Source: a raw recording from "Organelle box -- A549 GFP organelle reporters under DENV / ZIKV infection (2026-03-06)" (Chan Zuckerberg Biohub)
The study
Live A549 human lung adenocarcinoma cells, each well carrying one GFP-tagged organelle marker, are imaged in 3D every 6 h on a spinning-disk confocal, in two uninfected wells, one Dengue-virus-infected well and one Zika-virus-infected well. With this marker there are 9 dengue fields, 8 Zika fields and 18 control fields.

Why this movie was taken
It is one field of the dengue well (C1) in this systematic collection, not chosen for what it shows. Left panel: GFP-tagged MAP4, a marker for microtubules, as a maximum projection that may not span the cells' whole depth; gamma is 0.7 and the brightest parts can saturate. Right panel: label-free phase of the same field, one plane, reconstructed from brightfield. Scale 0.353 µm per pixel. There are only 4 frames, at 0, 6, 12 and 18 h after the first; filming began a few hours after virus was added, dose not given. No channel reports which cells are infected. Cells can move, divide or detach unseen between frames. Bleaching, drift and focus are not corrected. Fields of one well may overlap and are not independent replicates.

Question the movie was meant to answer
What, if anything, changes in the MAP4 signal and in the cells' number, shape and arrangement over 18 h in a dengue-infected well, and does it differ from the uninfected and Zika wells?

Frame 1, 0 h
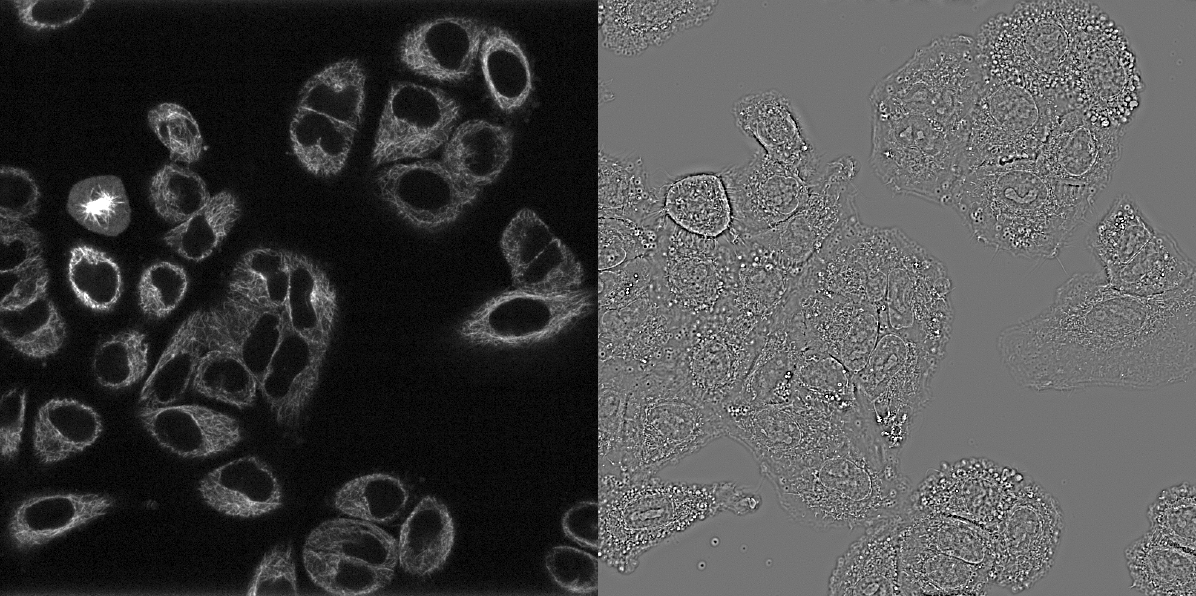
These A549 cells are lung epithelial tumour cells growing in cohesive islands. MAP4 binds along the microtubule lattice and stabilises it, so its GFP tag outlines the tracks on which dynein and kinesins move organelles and which are rebuilt into a spindle at mitosis. In other work, dengue enters by endocytosis and replicates on remodelled ER membranes near the nucleus, and flaviviruses can reorganise the cytoskeleton around these sites. The experiment asks whether that, or cell loss, becomes visible here.

At this first time point the culture looks healthy and proliferating. Most cells hold a fine interphase meshwork around a MAP4-free nucleus, often densest on one side, probably near the centrosome. The network stops short of the thin, spread margins seen in phase, although the projection may miss the basal microtubules. One rounded cell has dismantled its interphase array: MAP4 is concentrated in a compact spindle with radiating fibres, over a diffuse cytoplasmic pool, consistent with prometaphase or metaphase. Two closely paired cells share a straight MAP4-lined border and may be recent sisters. MAP4 brightness already varies between neighbours, and some cells are rich in granules or droplets. A few hours after virus addition, neither feature identifies infection; this is the baseline.

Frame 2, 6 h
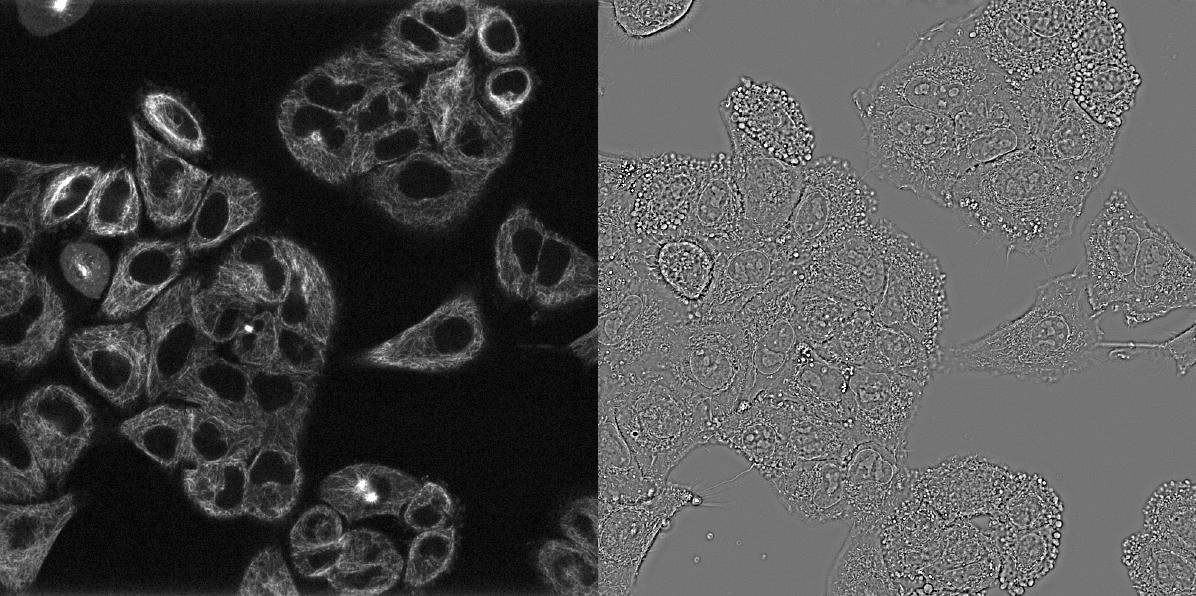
The population is still cycling 6 h on, with no clear loss of cells and no collapse of the microtubule array. Where the spindle-bearing cell stood, two small MAP4-rich interphase cells now lie side by side, probably its daughters. The rounded cell just below them, with a spindle-like focus over a diffuse cytoplasmic pool, occupies the place of a MAP4-rich interphase neighbour and is probably that cell now in mitosis, although a delayed original cannot be excluded. A further rounded cell, cut by the upper-left edge, holds a bright, radiating MAP4 focus, so it too is probably mitotic. In the lower island, one still-flat cell carries two bright MAP4 foci about 6 µm apart beside a MAP4-free nucleus, while its interphase filaments persist. That fits prophase, when centrosomes load microtubules before the nuclear envelope opens [PMC5778756]. A compact MAP4 spot between two small cells in the central island fits a midbody, the bundled microtubules left after cytokinesis.

MAP4 now fills about 57% of the cell-covered area, against 39% at 0 h, although that area barely grew, so the earlier gap at the margins may partly have reflected focal depth. The broad cell that lay against its neighbours on the right has moved its nucleus about 25 µm toward the central island. It has narrowed into a taper pointing the same way, probably its leading side, with a thin fibre still bridging the gap behind it. Droplet-rich, compact cells persist at island edges. None of this is a recognisable dengue signature.

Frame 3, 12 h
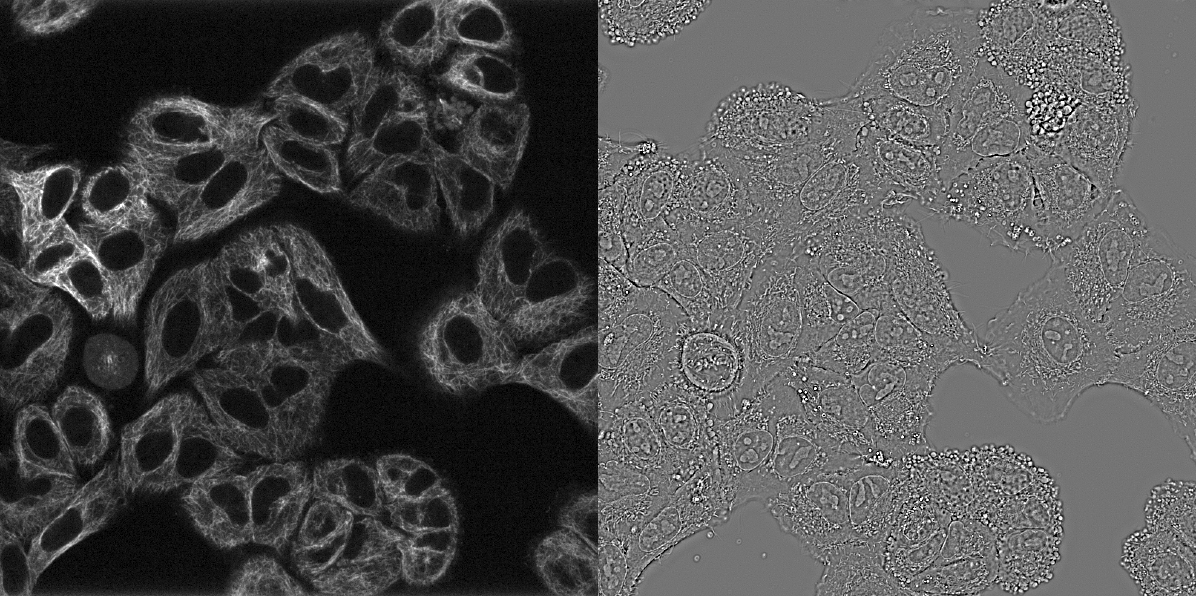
The islands are joining into a more continuous sheet through cell spreading, contact and probably division; cells now cover about three quarters of the field, against two thirds at 6 h. The isolated tapered cell has broadened, met the cells on its right and extended a thin lamella to the central island, where a cell's MAP4-lined process tapers toward it. Upper-left cells have spread across to the upper island. Their filaments remain long and ordered, so the interphase array holds.

In the lower island the two foci have gone and interphase cells occupy their place, consistent with completed division; the suspected midbody has also disappeared. Where the earlier rounded cell stood, two small MAP4-rich interphase cells now share a border, so it too probably divided. A different rounded cell has appeared about 35 µm away, where an interphase cell lay at 6 h. Its weak MAP4 spindle lies across a row of dense bodies in phase, probably chromosomes on a metaphase plate. Successive divisions of neighbours explain this more simply than one arrested cell, although without tracking the latter is not excluded. The upper-left edge cell is back in interphase form.

In the upper island, a tight cluster of vesicles in phase over patchy MAP4 is probably a dying cell. One such event cannot be attributed to dengue. The brighter MAP4 in a few left-hand cells may reflect expression or shape.

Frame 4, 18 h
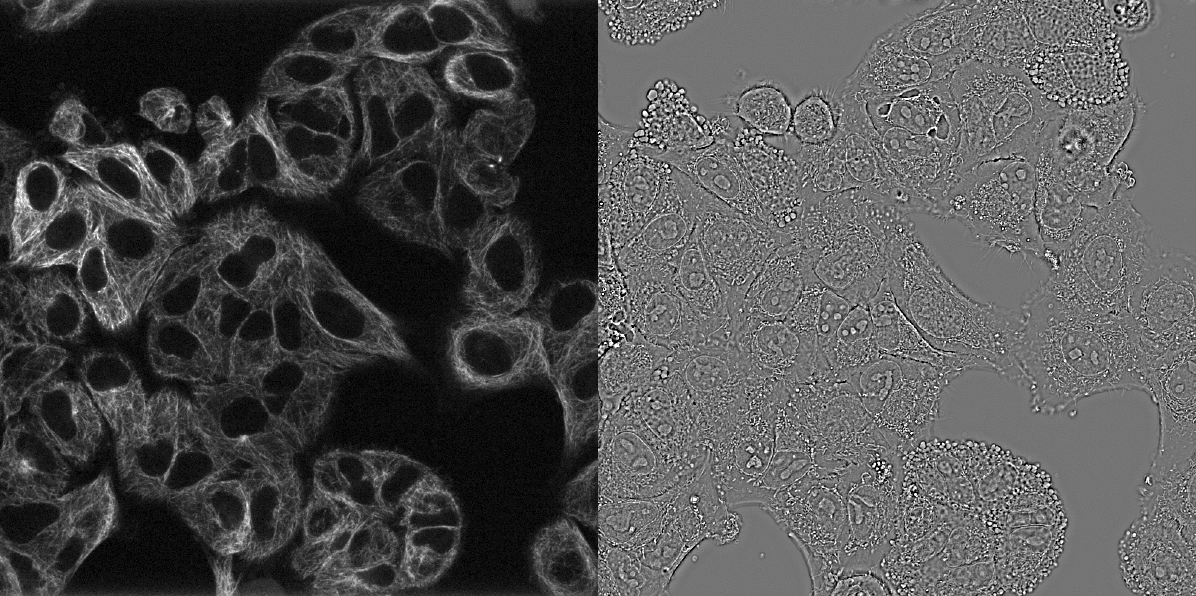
The population is still spreading and probably dividing, and its interphase microtubules remain intact at 18 h. Interphase cells fill the place of the rounded mitotic cell on the left, consistent with division, although slippage without division, or detachment with neighbours moving in, remains possible. Between the left group and the upper island, two small rounded cells now sit close together, each with MAP4 fibres converging on a bright focus. They are probably recent daughters rebuilding interphase arrays around their centrosomes, though rounding from stress is an alternative. In the upper island, two dim MAP4 cells face each other across a pair of short, very bright MAP4 bars about 4 µm apart. That arrangement fits a midbody, the two microtubule bundles flanking the last bridge between daughters. A smooth rounded cell with diffuse MAP4, cut by the lower edge, may be another mitosis.

The MAP4-rich bodies of the central and left cells have drawn together over margins that were already continuous in phase. The brightest left-hand cells carry long, aligned MAP4 bundles, fitting elongation under tension. The lower droplet-rich island stays compact.

The dying cell's vesicle cluster has gone. A dense body in phase now lies about 12 µm away, over one of the two dim cells; it could be the compacted remains taken up by a neighbour, but shedding is equally possible. A vesicle-rich cell beside the close pair and another at the upper edge may be stressed or dying. These isolated changes show no widespread cytopathic effect; assigning any to dengue needs infection status and comparison with the other wells.

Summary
MAP4 stabilises microtubules, the tracks for organelle transport that A549 cells dismantle at mitosis to build a spindle. Here the cells kept that cycle going while their islands spread.

At 0 h, most cells held a fine interphase network around a MAP4-free nucleus, and one held a strong, radiating spindle. At 6 h, small interphase cells lay near that site, probably its daughters; a flat cell in the lower island had two bright MAP4 foci beside its nucleus, fitting prophase, and two rounded cells held spindle-like foci. By 12 h, migrating and spreading cells had linked separate islands, interphase cells occupied the earlier mitotic sites, another neighbour had rounded into probable metaphase, and one cell had probably died. By 18 h, the sheet had spread further, the brightest cells carried long MAP4 bundles, and paired MAP4 bars between two dim cells in the upper island fitted a midbody. Two small rounded cells beside the left group could be recent daughters or stressed cells. The lower, droplet-rich island stayed compact. Division is inferred, because no cell was followed through it.

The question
This movie answers the question partly. From 0 to 18 h, cell-covered area rose from about 65% to 80% of the field, and nuclei counted by eye rose from roughly 40 to 60; growth and entry into the field cannot be separated without tracking. The interphase MAP4 network persisted, and its mean brightness where present fell only about 6%. Filaments became longer and more aligned in some cells but not across the whole field. One probable death at 12 h and a few vesicle-rich cells at 18 h are too few to show a cytopathic effect.

Three uninfected fields, from both control wells, behaved alike: cells spread, MAP4 brightness was steady, and the MAP4-filled share of the cell area jumped in the first 6 h (here 39% to 57%; controls 35–43% to 50–59%). A second dengue field matched. In one Zika field, cells spread similarly but MAP4 filled only 33% of the cell area at both ends, and the rise in nuclei looked smallest in a rough count; one field, with focus unchecked, cannot establish a Zika effect. In other work, Zika virus drew tubulin around the nucleus by 24 h in one cell line, whereas another study of a different line saw no apparent change [PMC10766649]. No such collapse appears here, but without an infection marker its absence cannot be tied to infected cells. So no difference from uninfected cells is evident in the fields compared, and a small effect, or one limited to a few cells, is not excluded.

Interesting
1. Spindle brightness varied widely: the strong spindle at 0 h and the bright edge cell at 6 h contrast with the weak spindle at 12 h. Mitotic stage, expression level or how much of a rounded cell the projection spans could explain it. Weak spindles also occur in an uninfected and a Zika field, and each rounded cell after 0 h whose earlier site lies in view stood where an interphase neighbour had been, so a dengue-induced delay is poorly supported. Imaging every 5 min with a DNA dye, then staining for viral antigen, would test it.

2. The lower island stayed rounded and granule-rich while neighbouring cells flattened, clearly so at 18 h. Tight adhesion, weak spreading or altered lipid storage could explain it. The pattern is fairly certain, but the granules' identity is not. It was present at 0 h, and compact granular groups also occur in an uninfected field, so infection need not be involved. Lipid dye, E-cadherin and viral-antigen staining would help.

3. Cells in contact in phase were separated by MAP4-poor margins, widest at 0 h and still visible at 12 h between the upper and central islands. Thin lamellae may contain few MAP4-decorated microtubules, but a projection that misses the basal layer is equally plausible. The early rise in MAP4-filled area was shared with uninfected wells, so it reflects spreading, recovery after handling or focal depth rather than dengue. Tubulin and actin staining with a full-depth stack would decide.

